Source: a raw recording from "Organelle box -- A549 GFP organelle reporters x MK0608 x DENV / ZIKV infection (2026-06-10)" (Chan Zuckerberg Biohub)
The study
Live human lung adenocarcinoma cells (A549), each well carrying one GFP organelle marker and one mCherry virus reporter, are filmed with or without dengue or Zika virus, and with MK-0608 (an inhibitor of viral genome replication) or its solvent DMSO.

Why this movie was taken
It is one of 16 fields of well C6, Zika virus plus DMSO vehicle. With this marker the archive also has Zika plus MK-0608 (30 µM) and uninfected wells with either treatment. Nobody chose it for what it shows. Top left: GFP-G3BP1, a stress granule marker (maximum projection, perhaps not the whole cell depth). Top right: label-free phase, one plane. Bottom left: mCherry pAL17, a Zika translocation sensor; from general knowledge, such sensors are anchored in the endoplasmic reticulum and enter the nucleus once cut by the viral protease. Bottom right: merge, GFP green, mCherry magenta. Spinning-disk confocal, 0.352 µm per pixel, fixed contrast, gamma 0.7; the brightest parts can saturate. Only 4 frames, 0, 6, 12 and 18 h after the first, which came a few hours after virus was added; dose not given. Cells can move, divide or detach unseen between frames. No bleaching, drift or focus correction.

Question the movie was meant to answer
Do the distributions of G3BP1 and the virus sensor, and the cells' appearance, change over 18 h, and if so in which cells and when?

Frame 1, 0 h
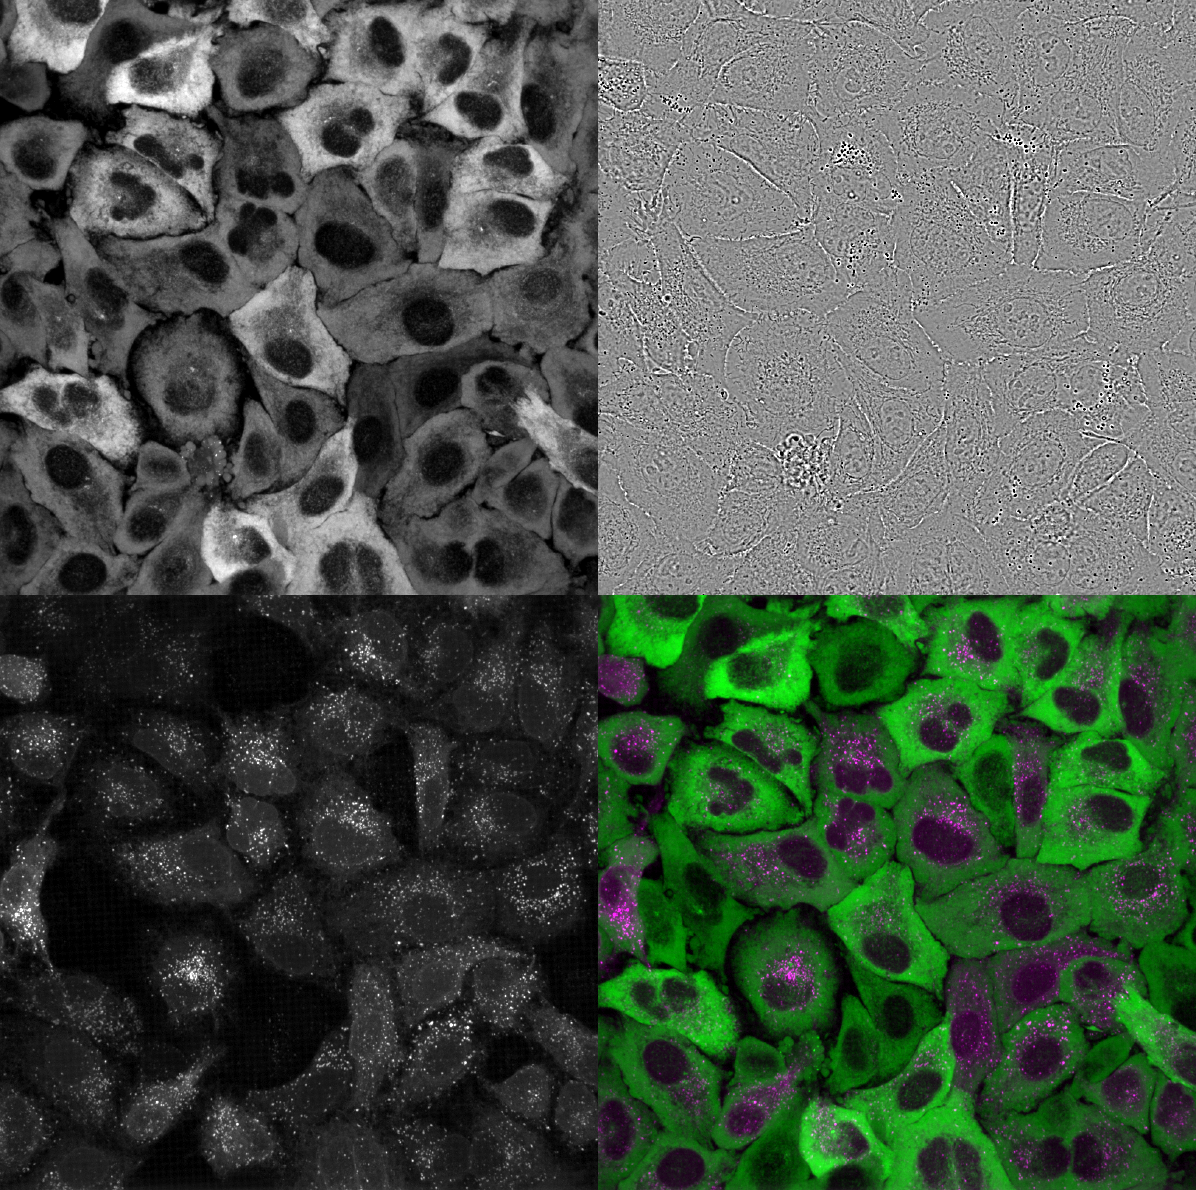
These are A549 lung epithelial cells, packed into a nearly continuous sheet a few hours after Zika virus was added. G3BP1 is a cytosolic RNA-binding protein. When stress stalls translation, it normally condenses with untranslated mRNA into stress granules. From other work, flaviviruses copy their RNA on remodelled ER membranes and often blunt this response, so infection need not produce granules. The sensor asks a separate question: has viral protease been made and cut the reporter free to enter nuclei? DMSO leaves replication unblocked.

For now the cells show no widespread stress response. G3BP1 is spread through the cytoplasm and largely excluded from nuclei, with only a few small specks in some cells, too sparse to call stress granules. Its level differs greatly between neighbours, probably reflecting unequal transgene expression. The sensor is also uneven, and some cells have almost none and cannot report infection. Elsewhere most of it is a diffuse cytoplasmic haze with a rim around many nuclei, as expected of a reporter still anchored in the ER and nuclear envelope. Bright puncta, often clustered beside the nucleus and perhaps mCherry accumulating in lysosomes, hold only about a fifth of the signal. Many nuclei carry a faint, even haze, about as bright as their cytoplasm. Uninfected cells show much the same at this time, so it is probably mostly baseline, and later change must be judged against it.

Several cells have lobed or paired nuclei, as uninfected A549 cells do here, and one blebbed cluster is probably a dying cell. Neither can be blamed on Zika.

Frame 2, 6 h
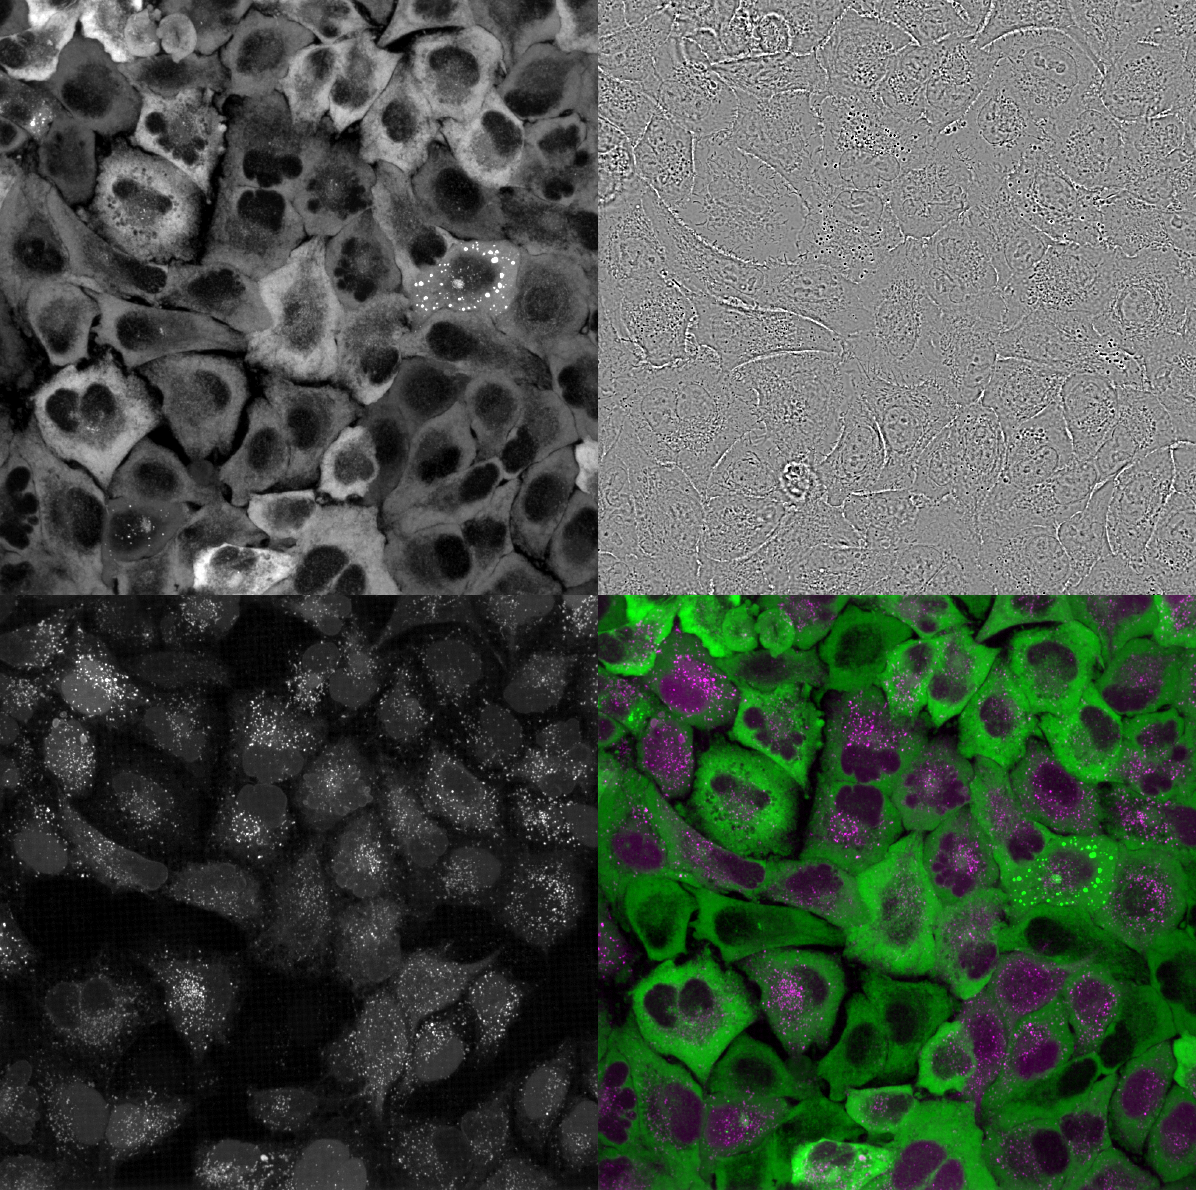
Zika's protease is probably becoming active in part of the sheet, while a stress granule response has begun in very few cells. Many sensor-positive nuclei now stand out as smooth discs brighter than their surrounding cytoplasm, clearly above the faint haze at 0 h. In the sensor-positive cells that could be measured, the median nuclear signal has gone from roughly equal to the cytoplasm to about twice it, which is what cleaved mCherry entering nuclei should look like. Reporter build-up or leakage is a weaker explanation, because nuclei in an uninfected DMSO field and an uninfected MK-0608 field stay close to their cytoplasm at this time, as do those in two infected fields with MK-0608. The cytoplasmic puncta persist.

One cell has packed G3BP1 into dozens of bright, rounded granules, and two others hold a few smaller foci. These resemble stress granules, suggesting stalled translation, perhaps triggered by sensed viral RNA. Abundant replication may not be needed for such rare early cases, since one of the two drug-treated infected fields also has two granule-bearing cells at 6 h. The granule-rich cell's nucleus is not among the brightest for the sensor, and most cells with bright nuclei keep G3BP1 diffuse. Protease activity, if that is the cause, therefore does not require granules, consistent with flaviviral suppression.

Another cell has G3BP1-free holes around its nucleus, probably vacuoles or swollen organelles. Many nuclei are deeply lobed, but some already were, and uninfected cells have such nuclei too.

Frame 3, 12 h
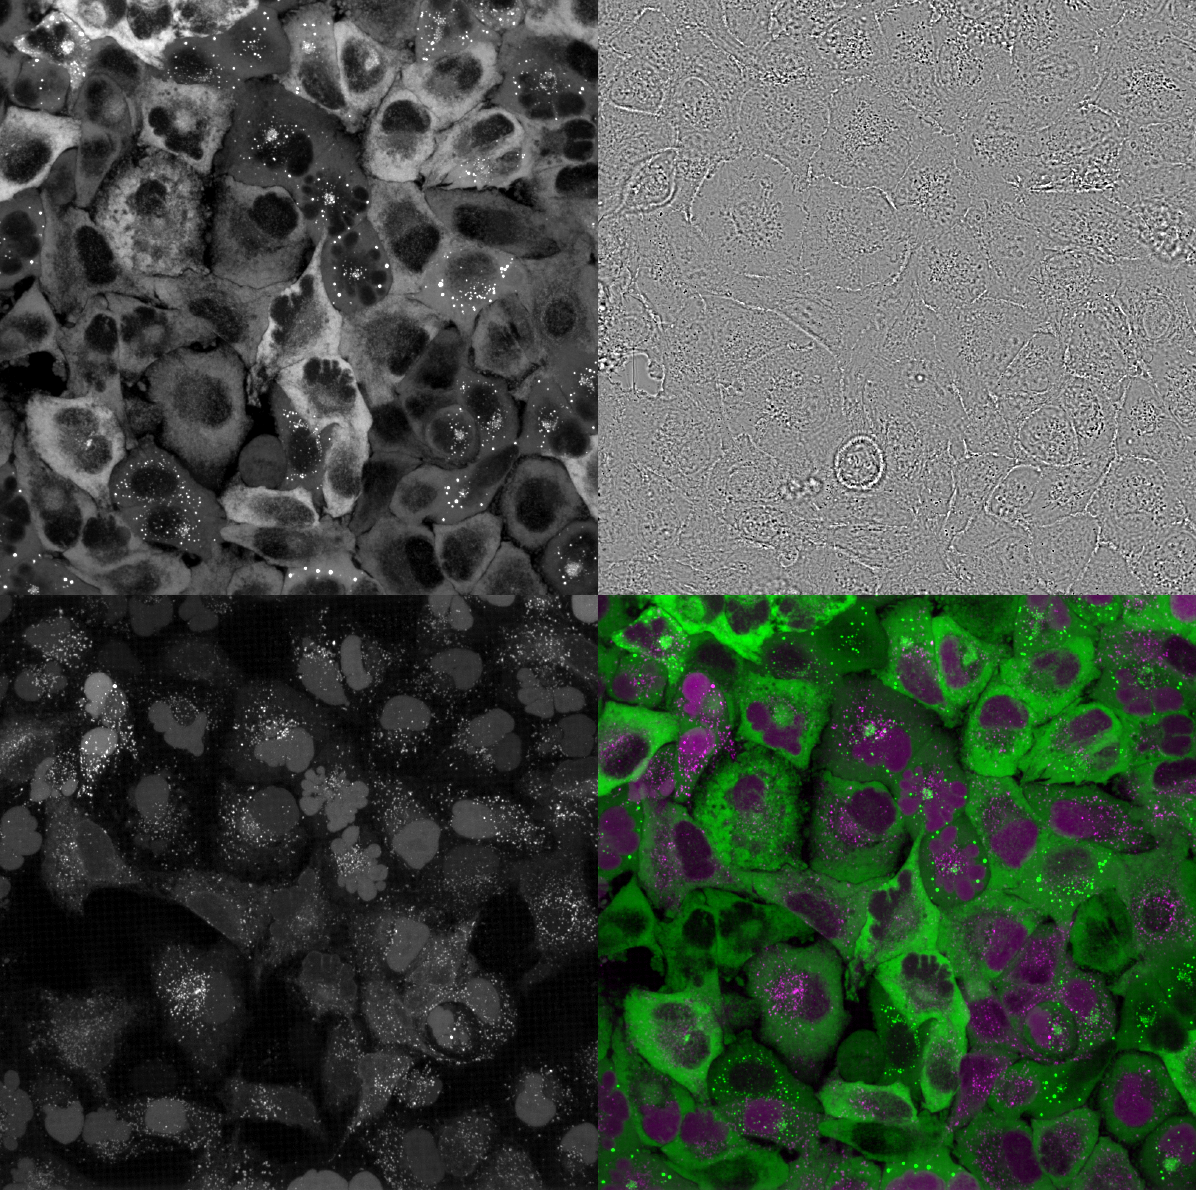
Stress granule formation has spread from three cells to about two dozen, still a scattered minority of the sheet, while nuclear sensor signal has strengthened in many cells as the cytoplasmic haze thins, as expected if viral protease is accumulating. Two neighbours with deeply lobed nuclei had diffuse G3BP1 at 6 h. Both now hold peripheral granules, a cluster of small foci among the lobes, and brighter sensor in their nuclei. Six-hour gaps hide which came first.

The pairing suggests replication and translational arrest can coexist, so any suppression of granules is at best incomplete. Many sensor-bright nuclei still lack granules. The first granule-rich cell apparently keeps its granules with little nuclear sensor, and some granule-bearing cells have almost no sensor to report with. Viral RNA sensed through PKR is a plausible trigger, but untested here.

A second arrangement of G3BP1 has also begun. In a few cells with bent or indented nuclei it collects as a rounded patch in the hollow, already bright in one of them, while the nucleus carries clear sensor signal. In other work, Zika gathers ER into a compartment beside the nucleus, around the centrosome (PMC13517270), so G3BP1 may be collecting at such a site, though no ER or viral marker shows it.

The vacuolated cell's cytoplasm has become mottled without granules. The sheet remains largely attached, and one rounded cell with a faint G3BP1-poor midline band is probably in mitosis.

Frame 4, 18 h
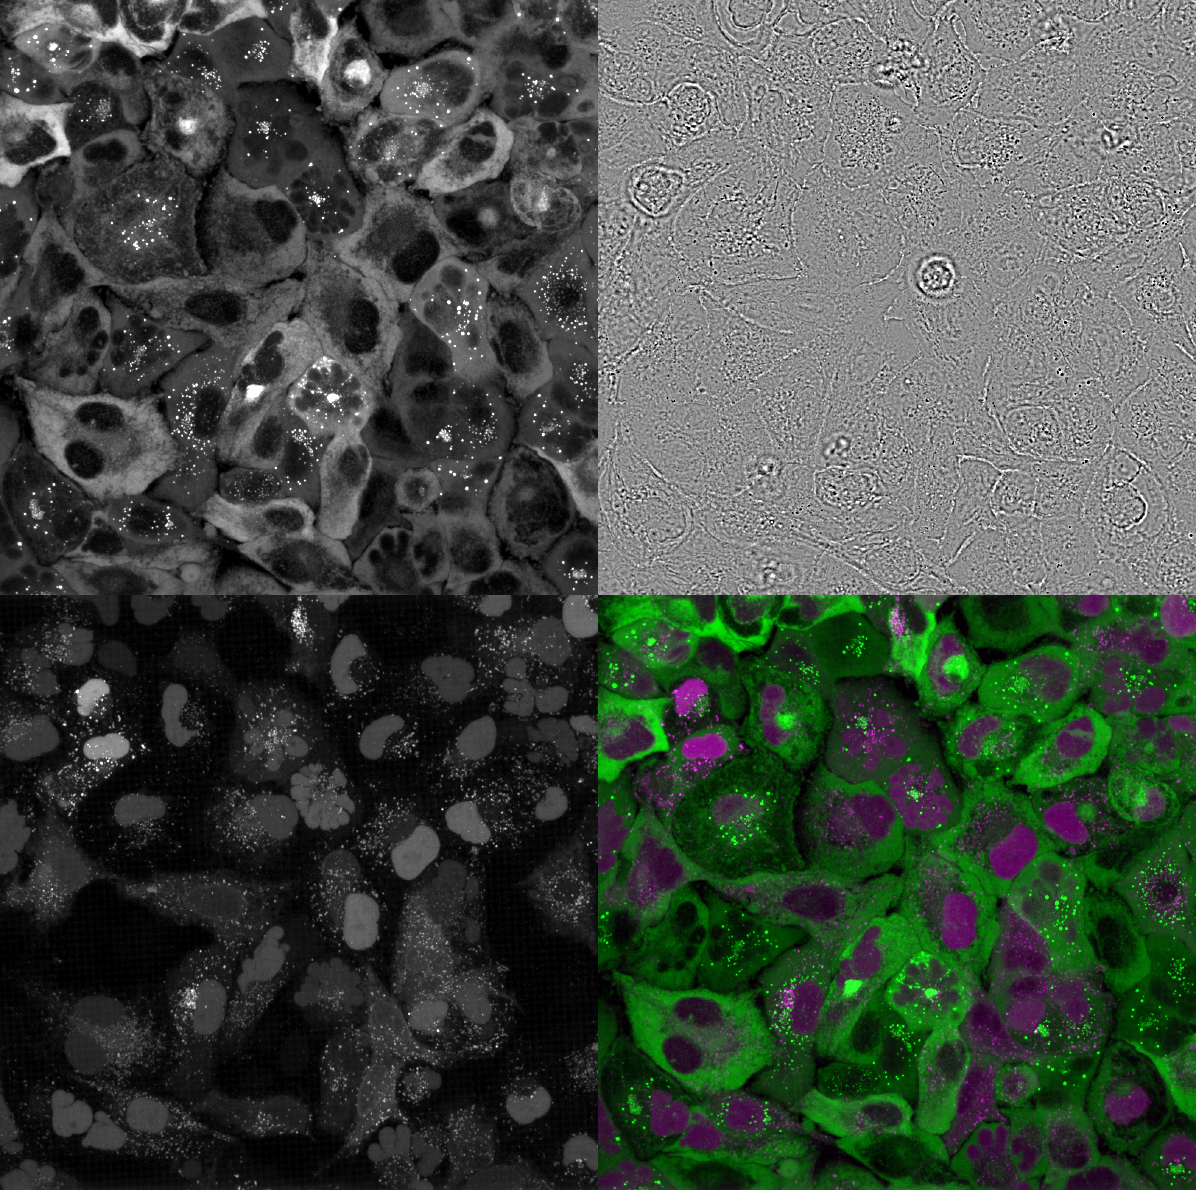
Stress granules now occupy more of the sheet, and G3BP1 is being gathered further into its second form, a large mass beside the nucleus. In several cells it fills the hollow of a bent nucleus; two of these had a fainter or looser patch there at 12 h. A cell with a finger-lobed nucleus has gone from diffuse G3BP1 to a bright central mass, spokes between the lobes and peripheral granules. Its elongated neighbour has a dense clump and now sensor in its nucleus.

The cells with masses in nuclear hollows also have clear sensor in their nuclei, several among the brightest, so this form appears to go with infection. In other work on A549 cells, Zika replication vesicles cluster on one side of the nucleus, at the microtubule-organising centre, in an aggresome-like body (PMC13288479), and Zika capsid co-precipitates with G3BP1 (PMC6613768). The masses may therefore be G3BP1 drawn to viral compartments, though coalesced granules or ordinary aggregates would look similar without an ER or viral RNA marker.

Other smooth nuclei fill intensely with sensor while G3BP1 stays diffuse, so infection signal and punctate granules remain uncoupled. The two brightest nuclei belong to cells that have rounded up, one of them with a granule cluster, perhaps failing under heavy infection. The mottled cell has apparently formed granules after all, with dimmer cytoplasmic G3BP1. Most cells remain attached, so these changes precede any widespread death.

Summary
Zika virus translates its RNA into a polyprotein that its own protease helps cut, while the host cell can halt translation and condense G3BP1 with stalled mRNA. At 0 h, A549 cells kept G3BP1 diffuse, and the sensor lay in an ER-like haze and cytoplasmic puncta with a baseline haze in many nuclei. By 6 h, many nuclei stood out with sensor, probably because protease was cutting it free. One cell held many stress granules and two held a few. By 12 h, about two dozen cells had granules, nuclear sensor had risen further, and a few bent nuclei had gathered G3BP1 in their hollows. By 18 h, more cells held granules, the masses beside nuclei were larger and brighter, mostly in sensor-positive cells, and some smooth nuclei were intensely sensor-bright with G3BP1 still diffuse. Infection signal and stress response thus rose together across the sheet without being matched cell by cell. Most cells stayed attached; a few rounded, probably to divide or die.

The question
Largely answered at the level of the sheet. Both distributions clearly change. Median nuclear sensor, relative to cytoplasm, goes from about 1.2 at 0 h to about 2 at 6 h and roughly 3 by 12 to 18 h. Granules are rare at 6 h, then make their largest jump by 12 h. A second field of the same well shows both changes. Two uninfected fields, one per treatment, show neither granule-filled cells nor a sustained nuclear rise. In two infected fields with MK-0608, nuclear sensor still rises but mainly after 6 h, and only a few cells form granules. Infection is thus the likely cause, and most of the granule response probably depends on replication, though the drug appears to delay protease activity, not abolish it, and one well per treatment is limited evidence. Some cells show both changes, others only one, and sensor-poor cells cannot report. Cell appearance changes less: some nuclei bend around G3BP1 masses and one cell becomes vacuolated, then mottled. Deeply lobed nuclei also occur without virus. Six-hour gaps hide the order of events within cells.

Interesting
1. G3BP1 masses fill nuclear hollows from 12 h, clearest at 18 h, in cells with clear nuclear sensor. I saw none in the uninfected or drug-treated fields. They could be G3BP1 drawn to viral ER compartments, or aggregates at the centrosome; in A549 cells Zika vesicles themselves cluster there in an aggresome-like body (PMC13288479), so the two may coincide. The location is clear, the identity uncertain. Stain for double-stranded RNA, NS3, ER and a centrosome marker, and test whether cycloheximide, which dissolves typical stress granules, disperses them.

2. Many granule-bearing cells have dim cytosolic G3BP1, while several of the brightest cells stay diffuse. High reporter expression alone therefore seems unlikely to cause granules. The difference is modest on average and the first granule-rich cell was not dim. Dimness could precede granules or result from sequestration and reduced synthesis. My confidence is moderate; track each cell's intensity every 10 minutes and measure total G3BP1.

3. The most intensely sensor-filled nuclei at 18 h seldom sit in cells with scattered granules, but several have a perinuclear G3BP1 mass, and one of the two brightest has a granule cluster in a rounding cell. Advanced infection may shift G3BP1 from granules to the perinuclear site, or these cells may simply express more sensor. My confidence is low. Normalise nuclear to total sensor, stain viral protein, and challenge cells with arsenite to see whether they can still form granules.

